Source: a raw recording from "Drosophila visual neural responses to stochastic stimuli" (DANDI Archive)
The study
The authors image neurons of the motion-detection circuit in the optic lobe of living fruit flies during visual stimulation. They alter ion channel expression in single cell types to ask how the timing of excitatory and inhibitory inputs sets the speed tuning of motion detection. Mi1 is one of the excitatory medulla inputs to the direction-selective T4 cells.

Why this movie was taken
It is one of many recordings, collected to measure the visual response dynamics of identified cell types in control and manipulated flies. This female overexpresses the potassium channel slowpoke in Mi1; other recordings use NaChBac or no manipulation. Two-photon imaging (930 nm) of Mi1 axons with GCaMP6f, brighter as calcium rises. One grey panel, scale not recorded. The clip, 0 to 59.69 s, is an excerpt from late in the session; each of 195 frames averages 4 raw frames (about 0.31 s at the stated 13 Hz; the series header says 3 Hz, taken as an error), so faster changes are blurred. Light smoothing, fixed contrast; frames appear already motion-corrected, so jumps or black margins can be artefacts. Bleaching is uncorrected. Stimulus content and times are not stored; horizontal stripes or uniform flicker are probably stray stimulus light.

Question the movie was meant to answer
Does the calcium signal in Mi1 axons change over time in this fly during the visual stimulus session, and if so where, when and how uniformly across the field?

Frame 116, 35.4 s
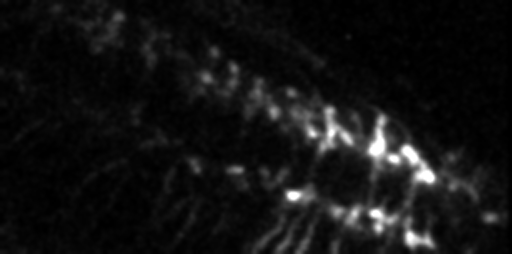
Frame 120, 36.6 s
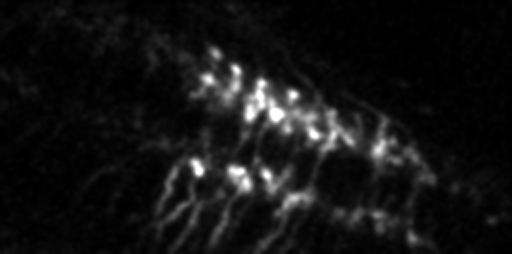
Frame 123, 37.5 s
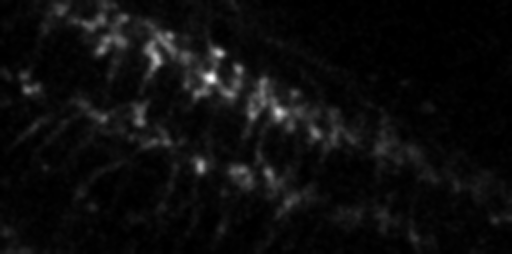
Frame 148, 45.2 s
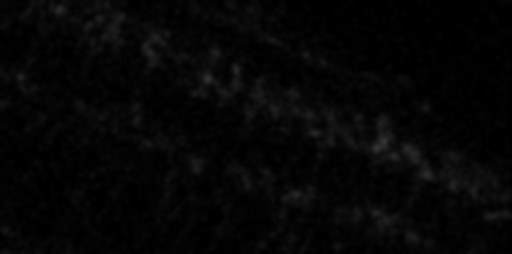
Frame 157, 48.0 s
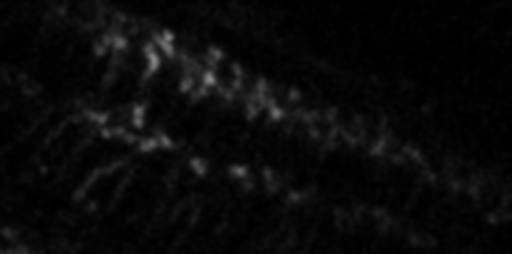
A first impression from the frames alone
Outer neurites dominate early in each response, links between the layers late. The notes call the response near-simultaneous through each cell, but the compartments seem ordered. At 48.6 s outer neurites of the active columns are very bright and links are thin. At 49.2 s both are bright. At 50.2 s links stay clear while neurites have weakened. At 54.8 to 55.1 s outer neurites stand out before most links, while at 57.8 to 58.2 s links and terminals persist with almost no outer neurites. The 35.4 to 37.5 s sweep is similar. The order is the same for both sweep directions, so it does not simply follow neighbouring columns. In known anatomy L1 input arrives distally and output leaves proximally. Faster calcium entry and clearance in distal neurites, slower clearance in the axon shaft, or indicator diffusion could explain it. A small stimulus-locked plane shift is the main rival.

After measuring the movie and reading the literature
Parts of a fly neuron fade at different speeds
In three strong responses of one fly, calcium in the fibres below the two bright layers of Mi1 neurons faded sooner than in the shafts joining those layers, but this was not detected in the same fly during weaker flickering activity.

Mi1 neurons carry ON signals through the layers of the fly medulla. In this fly three strong responses cross the columns, the first from right to left and the second from left to right. The first reader saw thin fibres dominate early and the links between two bright layers late.

The evidence against a general claim comes first. With the same measuring regions in the same fly, no difference appears in the earlier, weaker flickering activity (frames 1-76). None appears in one slowpoke movie with the same view, even though an artificial delay added to its links was recovered. The order was seen in two of four testable excerpts. The only control does not resolve the links.

Within the three strong responses the observation holds. The link signal is centred later than the fibre signal in 11 of 12 comparisons over four column groups, and it falls later in 11 of 12. The exception is a group with very weak links. The 11 lags are 0.4 to 2.1 averaged frames, or about 0.1 to 0.65 s. Some individual segments disagree, mostly in the first response. The pooled difference survives moving the regions and exceeds that of random segments. In three groups links look like a slowed copy of the fibres, never the reverse. A NaChBac fly shows the same order in both halves of its movie, so slowpoke is not required.

Averaging four raw frames cannot create an order between regions, but it hides onset detail. Line scanning could add about 0.06 frame, and clipping does not affect fibres or links. A global shift of the imaging plane fits poorly, because each column follows its own schedule, but there is no static marker. Fibres were not traced to their own links, so mixing of neighbouring cells remains possible, although reversing the sweep does not reverse the order.

The cause is untested. Different calcium or indicator kinetics in different parts of Mi1, exposed by large responses, is my preferred explanation at about even odds. A fixed kinetic difference should have shown in the flicker too. The reader's account of input arriving first at the distal side is weak: late curved fibres joining the outer face of the upper band suggest that it is M1, so the quick fibres may be the axon beyond M5. That is inference from shape.

The record does not mention this and the paper could not be opened. The nearest work I opened reviews slower calcium decay in larger compartments of mammalian neurons. What is left as new is this order in Mi1, in two of four excerpts.

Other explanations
Neighbouring cells (0.2): fibres and links grouped by position may belong to different cells with different receptive-field times. A fixed offset should reverse with sweep direction, and does not, but single cells were not traced. Stimulus dependence fits this rival, since it would vanish under field-wide flicker; the NaChBac repeat is against it only if that stimulus is uniform, which is unknown.

Plane shift (0.1): each column's parts follow that column's own schedule (response 2 half-fall: N A 160.6, B 161.6; K A 162.1, B 163.6, D 165.4), unlike one global shift. Not excluded: no static marker, and the faint tract brightens in responses. Apparent lateral shifts reach 2 px; 3 px region jitter does not change the result.

Out-of-focus light or indicator saturation (0.15): haze from the bright bands could lengthen link traces, although flank subtraction increases the lag. Saturation in bright arbors could feed longer tails into links by diffusion and would explain why only large responses show it. Links themselves are no brighter than fibres in most cases.

Processing (0.05): averaging 4 raw frames blurs time for all regions equally and cannot create an order, but hides onset detail and means sub-frame lags come from trace shape. Line-by-line scanning spans at most 1/4 of an averaged frame over the whole field; mean N-K separation is about 59 of 254 rows, so about 0.06 frame against 0.8 seen. Smoothing and clipping do not explain it. The excerpt matters: only its second half shows the effect.

Signal travelling from input to output: not supported. Mostly a tail difference, too slow for conduction (inference), and polarity may be reversed.

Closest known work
Nearest: PMC6664352 (opened passages), a review. Same: calcium decays at different rates in parts of one neuron (soma about 150% of proximal dendrite, attributed to volume). Differs: mammalian cortical cells, milliseconds. Left as new: this fibre-before-link order in Mi1, in 2 of 4 excerpts.

PMC6079023 (opened passages): calcium indicators in Mi1, one region over layers 8-10, ex vivo; no compartment comparison.

PMC7655108 (opened passages): a receptor overexpressed in Mi1 sits in M1 and M5, where its dendrites arborise; anatomy only.

PMC3240529 (opened): model in which dendrite diameter sets calcium transient size; not fly, not timing.

PMC7485980 (opened passages): calcium in L2 terminals; no Mi1 timing.

PMC5818553 (abstract only): GCaMP dynamics and clearance differ between Drosophila motor terminal types, not along one cell.

PMC2034355 (abstract only): spine and dendrite kinetics.

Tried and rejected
Pixelwise timing maps: dominated by the sweep, replaced by column groups.

Claim that the lag is a fixed property of Mi1: dropped, because the same segments show none in frames 1-76. Individual early column fits did give positive lags for C (0.52 K on N) and D, E (0.31, 0.64 K on T), but the pooled segment test does not.

Stray light as the sole reason for the negatives: subtracting a dark-corner trace did not reveal a lag in either.

Temporal smoothing of rec_15982951: no lag, K-N -0.07.

Static tract as focus marker: brightens in responses.

Automated lag maps: used only as a screen.

